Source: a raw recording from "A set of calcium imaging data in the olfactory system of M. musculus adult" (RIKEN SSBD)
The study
Two-photon GCaMP calcium imaging in living adult mice, at several stages of the olfactory system (sensory neuron cell bodies, their axon terminals in glomeruli, mitral/tufted cells). The collection was made to compare activity during nasal airflow with activity during odors at several dilutions.

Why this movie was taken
It is one odor trial of a series that also includes increased-airflow trials. It shows olfactory bulb glomeruli; the labelled structures are inferred to be mitral/tufted cell dendrites. Odor: amyl acetate 1:2000 (inferred from the file label). Artificial sniffing, one cycle per 0.6 s (inferred). Stimulus times were not recorded; onset at about 43 s is inferred from sampled trials of the series, and the end is unknown. GCaMP variant and mouse line are not given. Both panels show the same 493 x 24 µm strip (0.66 µm per pixel, enlarged 3x). Top, gray: fluorescence, lightly smoothed. Bottom: dF/F against the mean of 36-41 s (black no change, red +30%, yellow +80%, white +150% or more, blue -25%, cyan -50%), blurred by 4 µm. Excerpt 36.0-63.8 s of a 70 s recording; 265 frames, 0.105 s apart, each the mean of 3 scans. No motion or bleaching correction, so drift or bleaching can mimic change.

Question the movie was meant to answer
Does fluorescence along the strip change around odor presentation or with the sniff cycle, and if so where, when and in which direction?

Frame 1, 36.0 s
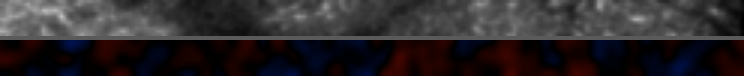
The strip crosses the surface of the olfactory bulb, where mitral and tufted cells probably supply the labelled dendrites. Each of these cells typically sends one apical dendrite into a single glomerulus, where its tuft receives glutamate from sensory axons that all express the same odorant receptor. GCaMP in the tufts reports calcium entering through synaptic receptors and voltage-gated channels, so it follows excitation and spiking indirectly and with some lag. Periglomerular and short-axon cells, known from other work, inhibit the tufts and can push calcium below its resting level. Airflow alone can also drive sensory neurons, many of which are mechanosensitive, so artificial sniffing may pace the tufts even without odor. The experiment will ask which glomeruli amyl acetate excites or suppresses on top of that drive.

The dendrites are now in their pre-odor state, about 7 s before the inferred onset. Their resting fluorescence forms mottled bright stretches, probably glomerular neuropil, separated by darker gaps that may be periglomerular borders or vessels. Small, weak rises and dips are scattered across them without filling any whole stretch, as expected from noise, slight movement or ongoing activity around a baseline that includes this moment. A single frame cannot reveal sniff coupling.

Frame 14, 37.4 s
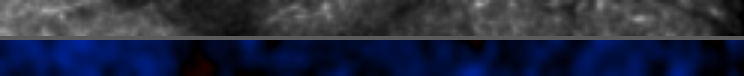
The tufts are still in their pre-odor state, but their calcium already rises and falls about once per artificial sniff. Fluorescence is low across most of the strip at 36.2, 36.8 and 37.4 s, and slightly high in between, near 36.5 and 37.0 s. The spacing of about 0.6 s matches the inferred cycle, as if each airflow pulse drives sensory axons to release glutamate and calcium then partly clears before the next. In other work, airflow alone drives sensory axons in about half of all glomeruli (PMC13116878).

The swing is largest at the left end, roughly 10-15% from trough to peak, smaller right of the middle and at the right end, and weak in the dim gap. A uniform change in brightness would not give such differences. Brief movement from breathing or pulse remains possible, because only two full cycles have passed and airflow itself was not recorded.

No glomerulus shows a lasting response. A rise must outlast one cycle and exceed this rhythm to count as an odor response.

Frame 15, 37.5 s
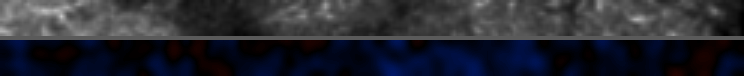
The tufts are coming out of the low phase of a sniff cycle and are still in their pre-odor state. Within 0.1 s fluorescence returns close to baseline at both ends of the strip, rising from about 9% to 2% below it at the left end, while the stretch right of the middle stays about 5% low.

Such a quick, repeated rebound is what a new airflow pulse would produce if it made many sensory axons release glutamate at nearly the same time. Recovery from a single bout of inhibition need not recur at the sniff interval. The late recovery right of the middle could mean that its sensory input arrives slightly later in the cycle, because glomeruli are known to prefer different sniff phases, although noise or tissue tilt cannot be excluded from one cycle. No patch rises above the rhythm, so there is no sign of a focal response.

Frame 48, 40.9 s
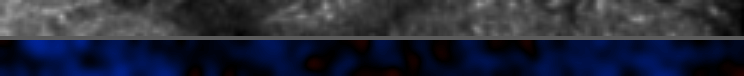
Airflow continues to pace the tufts through the pre-odor period. The left end swings by about 12% from trough to peak on nearly every cycle, and the stretch right of the middle and the right end by about 8%, at intervals of 0.60 s. The right end peaks first, the left end about 0.03 s later and the stretch right of the middle about 0.1 s after the right end. That order holds from cycle to cycle, and the timing changes at the dark border between glomerular territories. This fits groups of tufts whose sensory axons prefer different sniff phases.

Sideways movement at this rhythm is only about 0.1 µm, while even a 0.5 µm shift would alter the brightness of these stretches by less than about 1%. Movement in depth could contribute, but does not readily explain both the local amplitudes and the fixed lags.

The rise at the left end near 38.2 s is one of these cycles. A compact rise in the middle at 38.1 s, about 6% and gone within 0.3 s, has no regular successor and may be spontaneous input or noise. The low signal at 40.9 s is the next trough, not suppression.

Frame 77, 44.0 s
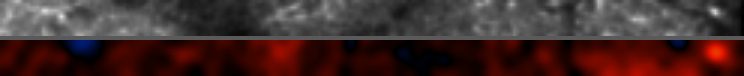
A small bright structure beyond the right-end stretch responds first, probably to the first amyl acetate reaching the nose. Having shown little sniff rhythm, it leaves baseline at about 43.6 s and is roughly 40-45% up by 43.8 s. It may be a dendrite or a juxtaglomerular cell; periglomerular and short-axon cells respond to inhalation faster than mitral or tufted cells in other work (PMC6597857).

Between 43.8 and 44.0 s the larger territories follow. The right-end neuropil reaches about 12% above baseline on average, ending at its dark border, and the left end stays slightly above baseline at a moment when its sniff cycle should be at a trough. The rise along roughly 85 µm of the right end suits one glomerulus in which odor-driven glutamate depolarizes tufts sharing the same sensory input.

Until then the 0.6 s rhythm was unchanged: the weak rises at 42.0-43.0 s were its peaks, and the dip before 43.5 s was its trough. The new rise exceeds that rhythm, but only persistence can separate an odor response from one unusually strong sniff.

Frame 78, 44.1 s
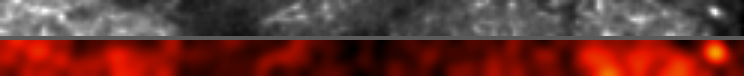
Calcium is now rising in the tufts of at least two glomerular territories, probably as odor-laden sniffs drive their sensory axons. The right-end stretch climbs from about 12% to 27% above baseline on average, and the small bright structure beyond it from about 40% to 65%. In the same 0.1 s, the broad left-end stretch jumps from near baseline to about 20%, ending where its bright neuropil meets the darker gap.

The left end is due for its next sniff peak at this moment, so airflow sets part of the timing. The jump nevertheless exceeds its pre-odor peaks of about 5-8%, which suggests that odor adds excitation to the same sniff-locked drive. A burst of tuft spiking could raise GCaMP this quickly. Movement is a poor explanation, because the middle rises only about 5%.

Whether both territories stay elevated over several sniffs is still unknown.

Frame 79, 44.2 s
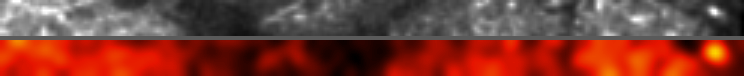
The tufts right of the middle now join the response. Their neuropil rises from about 11% to 22% above baseline within 0.1 s, along about 120 µm, enough for one or two glomeruli. The left and right ends reach about 32-34%, and the small bright structure about 75%.

The lag behind the left end need not mean weaker odor sensitivity. This stretch also peaked about 0.1 s after both ends in each sniff before odor, so its sensory input probably reaches a fixed, later phase of the cycle. What is new is the size: its earlier sniff peaks were only about 5%.

The dim middle gap rises by only about 6% and the compact patch by 10%, which argues against a uniform brightness change. The first odor-laden inhalation may therefore have driven all three territories, each at its own phase, although a change in airflow with odor delivery could also strengthen the drive.

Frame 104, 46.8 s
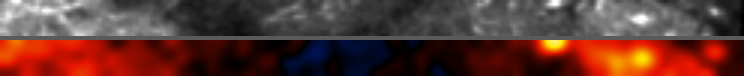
The tufts at both ends now hold their calcium up for more than 2 s, about four sniff cycles, which one airflow transient would not easily explain. The left end peaks at about 43% above baseline near 45.5 s, and the right end peaks near 50%, with a bright spot around 80-95% at its peaks. Calcium does not clear between sniffs, so each new burst builds on the last.

The right-end glomerulus has also moved earlier in the sniff. Before odor it peaked almost with the left end; now it leads the left end by about 0.12 s and the stretch right of the middle by about 0.25 s. Stronger excitation could bring its tufts to threshold sooner in each inhalation.

The stretch right of the middle gives a brief response: successive sniff peaks fall from about 24% to 24, 16, 10 and 9%, and its average returns nearly to baseline. The outer small structure fades from about 85% to 35%, while one just left of the dark border climbs past 100%. They may be separate dendrites or juxtaglomerular cells with different adaptation. The middle dips by only about 3%, which gives no clear evidence of lateral inhibition.

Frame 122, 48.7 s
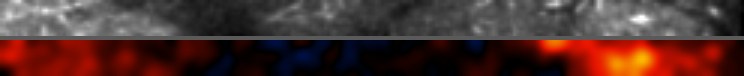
The tufts at the left end are losing their calcium response faster than those at the right. Successive left-end sniff peaks fall from about 33% to 29 and 23%, and the trough at 48.7 s is near 14%, while the core of the right-end glomerulus still reaches about 80-90% at its peaks and weakens more slowly. Weaker odor drive, receptor adaptation or inhibition of sensory terminals could explain the difference; in other work, habituation of glomerular responses came mainly from the sensory neurons (PMC4585128).

Every territory still follows the 0.6 s cycle, but at its own phase. The right-end core peaks at 47.7 and 48.2 s, the left end at about 47.8 and 48.3 s, and the stretch right of the middle at 47.9 and 48.5 s. The last of these merely swings about 5% either side of a level just above baseline, so its low point at 48.2 s is a sniff trough rather than suppression. A single tissue movement would not easily give adjacent territories peaks a quarter of a second apart.

The small structure beside the dark border fades from above 100% to about 55%. The dips in the middle are shallow and give no clear evidence of lateral inhibition.

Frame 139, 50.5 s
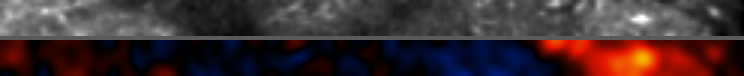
The left-end tufts keep following the sniff rhythm while the response beneath it runs down. Their peaks are about 22, 18 and 18% at 49.0, 49.6 and 50.2 s, and the troughs fall from about 10% to 3% by 50.5 s. The swing within each cycle, 8-10%, is slightly smaller than before odor, so what fades is mainly calcium carried over between sniffs. Receptor adaptation, presynaptic inhibition or fading odor could each reduce that sustained drive.

The right-end core remains about 50% above baseline on average, and its swing has grown to nearly 20%, about twice its pre-odor size. It peaks about 0.13-0.15 s before the left end and a quarter of a second before the stretch right of the middle. It is therefore rising while those territories are low, which looks like opposition but follows from their different sniff phases. The stretch right of the middle keeps its pre-odor timing and swing, which argues against a focal shift imposing this pattern.

The small structure beside the dark border rebounds to about 75% at 49.6 s and is back near 45% by 50.5 s.

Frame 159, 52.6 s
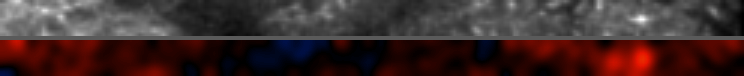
The right-end glomerulus is still driven on every sniff, but the drive is weakening about 9 s after the inferred odor onset. Its bright core peaks at about 80% above baseline at 50.7 s, 70% at 51.3 s and 75% at 51.9 s, then only about 50% at 52.4 s, and is near 35% by 52.6 s. The low points between these peaks are sniff troughs, at which calcium has partly cleared before the next inhalation. The surrounding neuropil peaks at about 33, 27, 29 and 18%. Fading odor, receptor adaptation or presynaptic inhibition could each reduce glutamate release; one weak sniff cannot show which.

The small structure beside the dark border fades to about 15%. The left-end tufts now alternate between baseline and about 10%, close to their pre-odor rhythm, so little odor response is left there.

The stretch right of the middle swings about 5% either side of baseline, much as before odor. It is low when the core is high because it peaks about 0.25 s later in the sniff, so no lateral inhibition is needed to explain the contrast.

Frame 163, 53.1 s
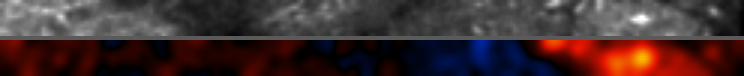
The right-end glomerulus answers the next sniff more strongly than the last. From its trough near 52.7 s, its core climbs to about 70% above baseline by 53.1 s, against about 50% at its previous peak. The surrounding neuropil and the small structure beside the dark border, now near 45-50%, rise with it. The new inhalation probably delivered more odor, or found the sensory axons and tufts less adapted, so that more of them spiked together. No cycle was skipped: the interval between these peaks is about 0.65 s, close to the inferred sniff. The left-end tufts stay near 5%, so the stronger burst is local.

As the core peaks, the neighbouring stretch right of the middle falls to about 5% below baseline on average, with patches lower. This is its usual sniff trough, no deeper than in the preceding cycles. Had the core's burst inhibited it laterally, a stronger burst should have deepened the dip; it did not, although one cycle is weak evidence.

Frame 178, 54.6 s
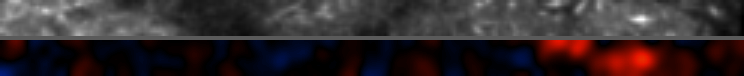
The right-end glomerulus keeps responding on each sniff, with slowly falling peaks. Its bright core reaches about 70%, 65% and 57% above baseline at 53.1, 53.7 and 54.3 s, then falls to 35-40% by 54.6 s, while the surrounding neuropil averages about 26, 27 and 21% at the peaks and 11% at the trough. Falling odor drive, receptor adaptation or presynaptic inhibition could leave calcium high only in the most strongly driven dendrites. The small structures beside the dark border fluctuate at roughly 25-50%, so they outlast much of the general neuropil signal.

The core's swing within each sniff, a little over 20%, is about twice that before odor, as expected if odor strengthens a drive that airflow alone paced weakly. The stretch right of the middle again peaks about a quarter of a second after the core, at 53.3, 53.9 and 54.5 s, and swings between about 5% below and 6% above baseline. Its timing and size match its pre-odor rhythm, so neither rhythmic lateral inhibition nor extra movement is needed.

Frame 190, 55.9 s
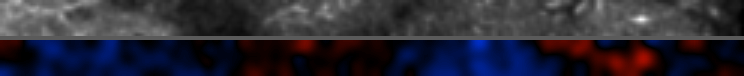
The right-end glomerulus is still being driven sniff by sniff, but less calcium remains between cycles. Its core peaks near 50% above baseline at 54.8-55.0 s and 55% at 55.5 s, and the structures beside the dark border rise strongly with the second peak. By 55.9 s the core is near 20-25%, its lowest since the response developed, and parts of its flanks are slightly below baseline. Weaker glutamate release, from fading odor, adaptation or presynaptic inhibition, would fit.

A slower fall now spreads beyond that glomerulus. The sniff peaks right of the middle slide from about 1% above to 1% below baseline and its troughs from about 7% to 11% below it, and the left end dips about 5% below baseline at 55.4 and 56.0 s. Because the rhythm continues on top of this sinking level, the tufts are still receiving sniff-locked input but probably less background excitation. The compact patch does not fall with them, which argues against simple dimming of the whole field. Lateral inhibition from the right-end glomerulus is unlikely, since its own activity is falling at the same time.

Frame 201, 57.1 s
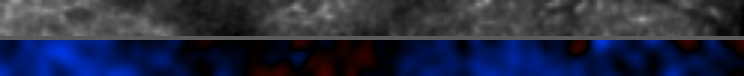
The right-end glomerulus loses its raised calcium about 14 s after the inferred onset. Its core makes one more peak of about 45% at 56.1 s, a small one of about 20% at 56.6 s, and by 57.1 s the core and its bright spot are at resting level. Sensory axons probably now release too little glutamate to make these tufts spike strongly, most simply because the odor has ended or thinned, though adaptation remains possible.

The left end sinks over the same second, from about 5% to 12% below baseline, while the stretch right of the middle stays about 8-10% below and the compact patch remains near baseline. So quick and uneven a fall does not fit bleaching. When airflow alone was increased in this same field, fluorescence fell below baseline in much the same way from about 55.6 s, which suggests that both falls follow the end of a stimulus. Weaker airflow-driven input after adaptation, or inhibition outlasting the stimulus, could take tuft calcium below its pre-odor average; slow focal drift is less likely but possible.

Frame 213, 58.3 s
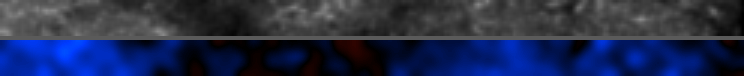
The right-end glomerulus gives one more weak burst and then falls silent. Its core rises from resting level to about 10-15% above it at 57.3 s, one sniff after the small peak at 56.6 s, and is back at baseline by 57.7 s; the following cycle, near 58.0 s, adds only about 2% to a level already below baseline. Sensory drive is probably fading from sniff to sniff as residual odor clears or adaptation persists. A small structure at the dark border fades last, reaching baseline by 58.3 s.

By then the right-end neuropil is about 10% below baseline and the left end about 17%. The left end's sniff swing has shrunk to about 5%, from 12% before odor. A 17% loss of brightness cannot by itself account for so large a loss of rhythm, so the tufts there probably receive or pass on less airflow-driven input, through adaptation or inhibition. The stretch right of the middle stays low but keeps its rhythm, whether the core is active or quiet, which further weakens the case for lateral inhibition from that glomerulus.

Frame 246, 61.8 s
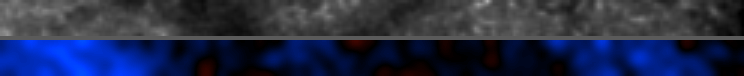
The tufts at both ends now sit in a sustained low-calcium state, with no new odor burst. The left end averages about 17-19% below baseline and the right-end glomerulus about 10-12% below, its formerly brightest core about 15% below.

Their response to each sniff is also much reduced. The swing is about 4% at the left end, against 12% before odor, and about 3% at the right end and in its core, against 8-10%. Right of the middle, where the odor response was weak and brief, the swing persists at about 6%, against 8%. Bleaching or a slightly dimmer focus would scale rhythm and brightness together and could not remove two thirds of the rhythm in just the territories that responded most. Sensory adaptation, or inhibition outlasting the odor, could weaken their airflow-driven activity and so explain both changes. Drift could still add to the fall in level.

The right end has returned to peaking almost with the left end, as before odor. The compact patch stays about 5-8% low. The near-baseline signal right of the middle at 61.8 s is one phase of its sniff cycle rather than a lasting recovery.

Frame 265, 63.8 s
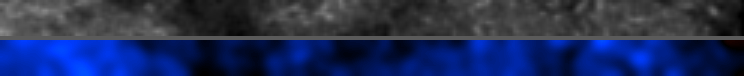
The tufts at both ends remain in their low-calcium state, with no new odor burst. The left end averages about 17% below baseline and the right-end glomerulus about 11% below, so they have not regained their pre-odor signal, and their sniff swings remain small at about 4% and 2-3%. Lost airflow-driven activity, through adaptation or lasting inhibition, fits both features better than bleaching, which would not remove the rhythm selectively. A contribution from drift to the level remains possible.

The stretch right of the middle still follows the roughly 0.6 s cycle: it is near baseline at 61.8 and 62.3 s and about 5% below at 63.0 and 63.6 s, but about 10-12% below in the troughs between. Because the rhythm persists with unchanged timing while the right-end glomerulus is quiet, inhibition driven by the odor response there cannot be its cause. Sideways movement at this rhythm is only about 0.15 µm, too small for such swings, so airflow-driven input is the likelier source, with some movement in depth not excluded.

Overall, the right-end glomerulus gives the clearest odor response, and the left end a weaker, briefer one.

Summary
Mitral and tufted cells probably supply the labelled dendrites. Glutamate from sensory axons excites their tufts in glomeruli, and GCaMP reports the resulting calcium. From the first frames, calcium rises and falls every 0.60 s, by about 12% at the left end and 8% right of the middle and at the right end, probably because airflow drives sensory axons on each sniff. A small structure beside the right end responds at about 43.6 s, and from 43.8 s the right end, the left end and the stretch right of the middle rise above this rhythm. The stretch right of the middle returns to its rhythm by about 46.5 s, and the left end by about 51 s. The right-end core lasts longest, with peaks of about 80-95% early, 70-80% near 51-52 s, 55% at 55.5 s and a last 10-15% at 57.3 s. While odor drives it, the right-end glomerulus peaks about 0.15 s earlier in each sniff. From about 55-57 s the strip sinks, to about 17% below baseline at the left end and 11% at the right, and the sniff rhythm at both ends shrinks to a third. Fading odor, receptor adaptation or inhibition could explain the decline.

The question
Yes to both, with inferred timing. Fluorescence rises around the inferred odor onset (43.6-44.2 s), strongly and lastingly in the right-end glomerulus, more briefly at the left end and briefest right of the middle. It falls below baseline from about 56 s. Fluorescence also follows the 0.6 s cycle throughout, before, during and after odor, with a fixed phase for each territory except the right end during odor. Sideways movement at this rhythm is only 0.1-0.3 µm, too small for the swings, and the rhythm weakens selectively where the response was strongest, so most of it is probably neural; movement in depth is not excluded and no airflow was recorded. In the airflow trial of the same field, the stretch right of the middle responds most (about 46%, against 13% with odor), whereas odor favours the right end (about 44%, against 28%). The odor pattern is therefore not simply an airflow response, although each condition was seen once.

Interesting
1. Odor shifts the right-end glomerulus earlier in the sniff by about 0.15 s, a quarter cycle, while its neighbour keeps its timing. This explains why the two seem to oppose each other without lateral inhibition. The airflow trial shows no such shift. Mitral cells are known to advance their phase during odor excitation, whereas tufted cells mainly change rate (PMC7378796). Confidence is high for the shift and low to moderate for that cell type; cell-type-specific labelling with recorded airflow and several concentrations would test it.

2. After the stimulus, the ends lose most of their sniff rhythm as well as their resting signal, whereas the weakly responding stretch keeps most of its rhythm. The airflow trial shows a similar fall, with the rhythm most reduced right of the middle, where airflow had excited the tufts most. Adaptation of sensory neurons or lasting inhibition would fit. Confidence is moderate to high that this is not bleaching, low for the mechanism. Imaging sensory terminals after the stimulus would show whether the loss begins before the synapse.

3. Small structures beside the right-end glomerulus follow their own time courses: the outer one leads the response and fades early, one left of the dark border peaks near 46.8 s at about 110% and fades with rebounds, and one at the border outlasts the neuropil until about 58 s. They may be different cell types or dendrites. Confidence is moderate for the difference, low for identity. Sparse labelling and volumetric imaging would help.

